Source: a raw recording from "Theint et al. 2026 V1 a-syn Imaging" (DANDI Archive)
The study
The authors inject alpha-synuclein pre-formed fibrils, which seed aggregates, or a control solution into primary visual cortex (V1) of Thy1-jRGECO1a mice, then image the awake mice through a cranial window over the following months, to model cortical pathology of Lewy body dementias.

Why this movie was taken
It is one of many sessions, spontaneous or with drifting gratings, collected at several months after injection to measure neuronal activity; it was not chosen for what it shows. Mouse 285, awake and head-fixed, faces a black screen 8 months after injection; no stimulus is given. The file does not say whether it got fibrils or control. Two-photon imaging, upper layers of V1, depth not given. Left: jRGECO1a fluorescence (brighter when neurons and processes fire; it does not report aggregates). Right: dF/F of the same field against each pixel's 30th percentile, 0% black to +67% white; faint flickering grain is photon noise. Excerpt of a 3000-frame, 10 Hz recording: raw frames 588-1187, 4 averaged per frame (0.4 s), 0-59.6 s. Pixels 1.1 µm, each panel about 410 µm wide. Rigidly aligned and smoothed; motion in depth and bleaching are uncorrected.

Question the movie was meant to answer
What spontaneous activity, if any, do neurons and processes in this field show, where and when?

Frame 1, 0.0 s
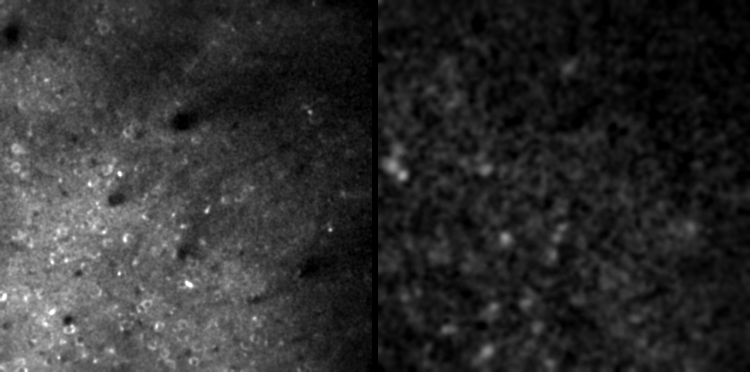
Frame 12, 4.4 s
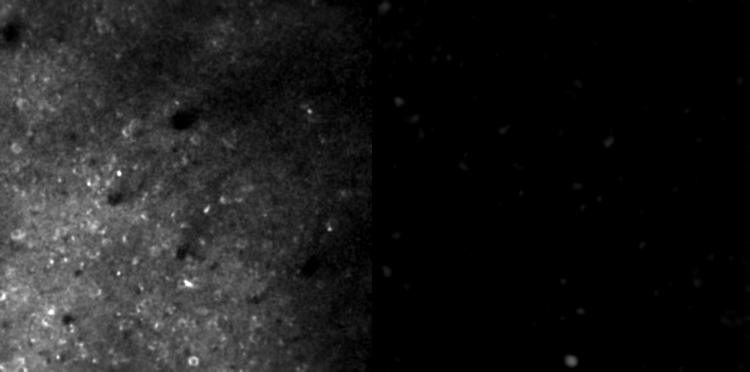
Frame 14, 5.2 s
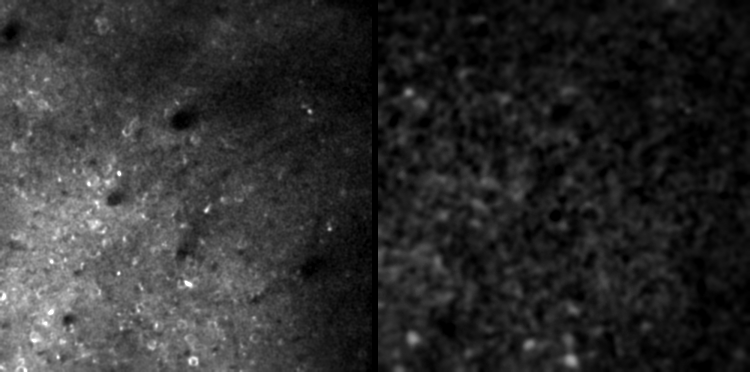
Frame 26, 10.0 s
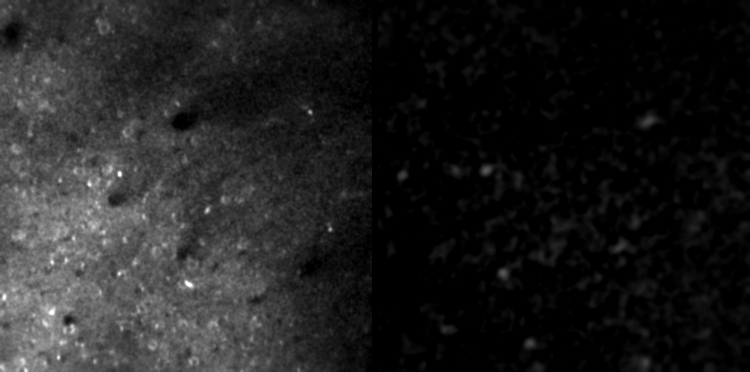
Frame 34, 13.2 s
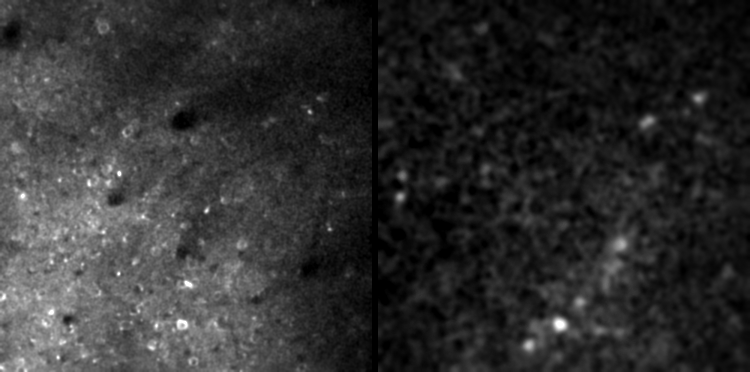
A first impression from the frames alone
The same two separated sites brighten together again and again. Seen, matched by eye on the sheets: both sites stand out in the same frames at 0.0, 1.6, 10.0, 13.2, 22.0 and 27.2 s, and faintly at 54.4 s. The edge site also appears alone at 18.4 and 28.8 s. The notes describe changing partners and did not link this fixed pair. Several joint events come with low neuropil (10.0, 22.0, 27.2 s), so a general rise does not explain them. Inference: the cells may share a specific input, be connected, or belong to a stable ensemble. The serious rival is a small focal shift that brings two structures into focus together: one site lies beside stable bright spots, and 27.2 s falls in the one clear displacement.

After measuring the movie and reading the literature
Distant cortical cells fluctuate together for a minute
In one minute of recording from the visual cortex of one awake mouse facing a black screen, two cell-sized spots 93 µm apart brightened and dimmed together far more closely than other pairs, probably because two neurons share a drive whose source was not tested, although small brain movements may add to it.

In one minute of an awake mouse facing a black screen, two cell-body-sized spots in visual cortex, 93 µm apart, rose and fell together. What would settle the cause could not be run: there is no depth stack, running or pupil record, full-speed frames, remaining raw frames or second session of this field.

The first reader named seven frames and the pair is visible in all seven, though four are weak. Traces from the fluorescence panel correlate at 0.84, first of 5,914 distant pairs. Allowing for the choice of the best pair, none of 500 shifted sets reaches it, although the largest comes very close (0.842 against 0.843). B is high at 12 of 14 peaks of A, and A at 13 of 18 peaks of B, more than any time shift gives. The frames listed as 'edge site alone' have a weak partner, not a silent one. A third spot about 200 µm away correlates with both (0.73 and 0.80), but its peak-by-peak match is no better than the best time shifts, so I do not insist on a trio.

Motion is the serious worry and is not fully removed. The two largest joint episodes coincide with a field-wide change like a shift in depth. Bright structures elsewhere are coupled to the pair, clearly over the whole clip and marginally outside those episodes. Components of the rest of the field predict the sites, and removing them lowers the correlation to 0.56, still the highest of all pairs. On the other side, 12 of 15 joint peaks come without a strong image change; in one of three strong changes the sites fall; the best-registered frames give 0.84 and the added light keeps its shape. Averaging and smoothing blur timing but would not link only two distant spots; uncorrected depth motion could. I put shared neural activity at about 75% and motion as the main cause at about 18%.

The source of the shared drive is inferred only. The sites were already raised before three of three strong image shifts, which would fit arousal or movement preparation, but three is few and one lies at the clip's start. Excitatory V1 cells are reported to be mostly unresponsive to running in darkness, and this line labels mostly projection neurons. Connection and lasting ensemble are untested.

The nearest paper opened describes coactive ensembles in resting mouse visual cortex; average awake correlations are near 0.02. What is left as new is one unusually tight, hand-picked pair. The source paper could not be opened.

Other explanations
1. Focal shift or other brain motion producing most of the pair's correlation, about 18%. For: 2 of the largest joint episodes coincide with field-wide image change; a masked template of that change has 2.2% gains and 0.8% losses (controls up to 0.34% and 0.015%) and tracks the sites (r 0.72; outside 0.46 with A, 0.48 with B). Small-event maps resemble it slightly (0.20 against null 0.10, SD 0.05, max 0.215) and contain more losses than the null (0.082% against 95th percentile 0.049%). Field components predict A, B and C in held-out frames (0.60, 0.54, 0.56; null 95th percentile 0.23-0.25). Bright structures are coupled to the pair. A bright structure at (207,210) falls with the pair (-0.48, -0.46). Against: 12 of 15 joint peaks without strong image change; the sites fall in 1 of 3 strong changes; 0.84 in well-registered frames and unchanged footprint. Small axial jitter below these measures is not excluded.

2. Neuropil or brightness rise, about 2%: global r 0.07 and -0.06, ring subtracted.

3. Scan-row artefact (A and B share rows), about 1%: row r -0.14 and -0.26, opposite sign.

4. Parts of one cell, about 2%: separate soma-sized spots, no connecting process seen.

5. Selection of the best of many pairs, about 2%: exceeded in 0 of 500 shifted sets, but by only 0.001 over the largest.

6. Direct or electrical coupling: cannot tell; a sub-case of shared activity.

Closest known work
Nearest: PMC8376248 (passages opened): coactive ensembles of layer 2/3 neurons in spontaneous activity of awake mouse visual cortex, tracked for weeks. Same kind of coactivity; differs in being population-level and tracked. Left as new: only this example, an unusually tight and graded pair in this dataset.

PMC4338011 (passages opened): awake V1 spontaneous pairwise r averages 0.023 over 26,350 pairs, weakening slightly with distance. Ours is a selected tail case from one-minute, 0.4 s averages; sizes not directly comparable.

PMC5030095 (passages opened): in darkness most VIP and PV neurons respond to locomotion, SST and excitatory cells largely do not. Speaks against a simple running drive if A and B are excitatory.

PMC7318612 (passages opened): z-motion substantially alters apparent correlation of synaptic signals with running. Same artefact class; synapses, not somata.

PMC8643497 (passages opened): after striatal fibril seeding, S1 pairwise correlations rise during whisking, not at rest. Different area and injection; our mouse's treatment unknown.

PMC6181368 (passages opened): Thy1-jRGECO1a labels mostly projection neurons; half-decay 110-180 ms.

PMC5946730 (abstract only): locomotion and V1 cell types in darkness.

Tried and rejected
Same field in other movies: the 2 other mouse 285 fields do not match.

Lateral shift, similarity, global brightness, row signal and the stable spot beside B as drivers: do not explain the pair.

Axial template, field components, 120 bright structures: real partial coupling, strongest in the large episodes, so motion is not fully rejected.

Order: zero-lag peak, no usable order at 0.4 s. Cross-correlation with image dissimilarity is weak and broad (0.04-0.37).

Trio claim narrowed: C's peak-by-peak match does not exceed the null. A fourth site at (324,95) is weaker (0.37-0.51).

Processing: the dF/F panel's 2.8 px smoothing and dim-pixel damping make faint spots look rounder and more distinct; the numbers avoid it by using the fluorescence panel, though ROI positions came from the dF/F panel. Four-frame averaging blurs timing and can merge events up to 0.4 s apart, but cannot link only two distant sites. Rigid alignment leaves depth motion, which could. A 60 s excerpt of 300 s limits the claim to that minute. No z-projection was used.

A check stopped with an error after its main results; the rest was rerun in a check.

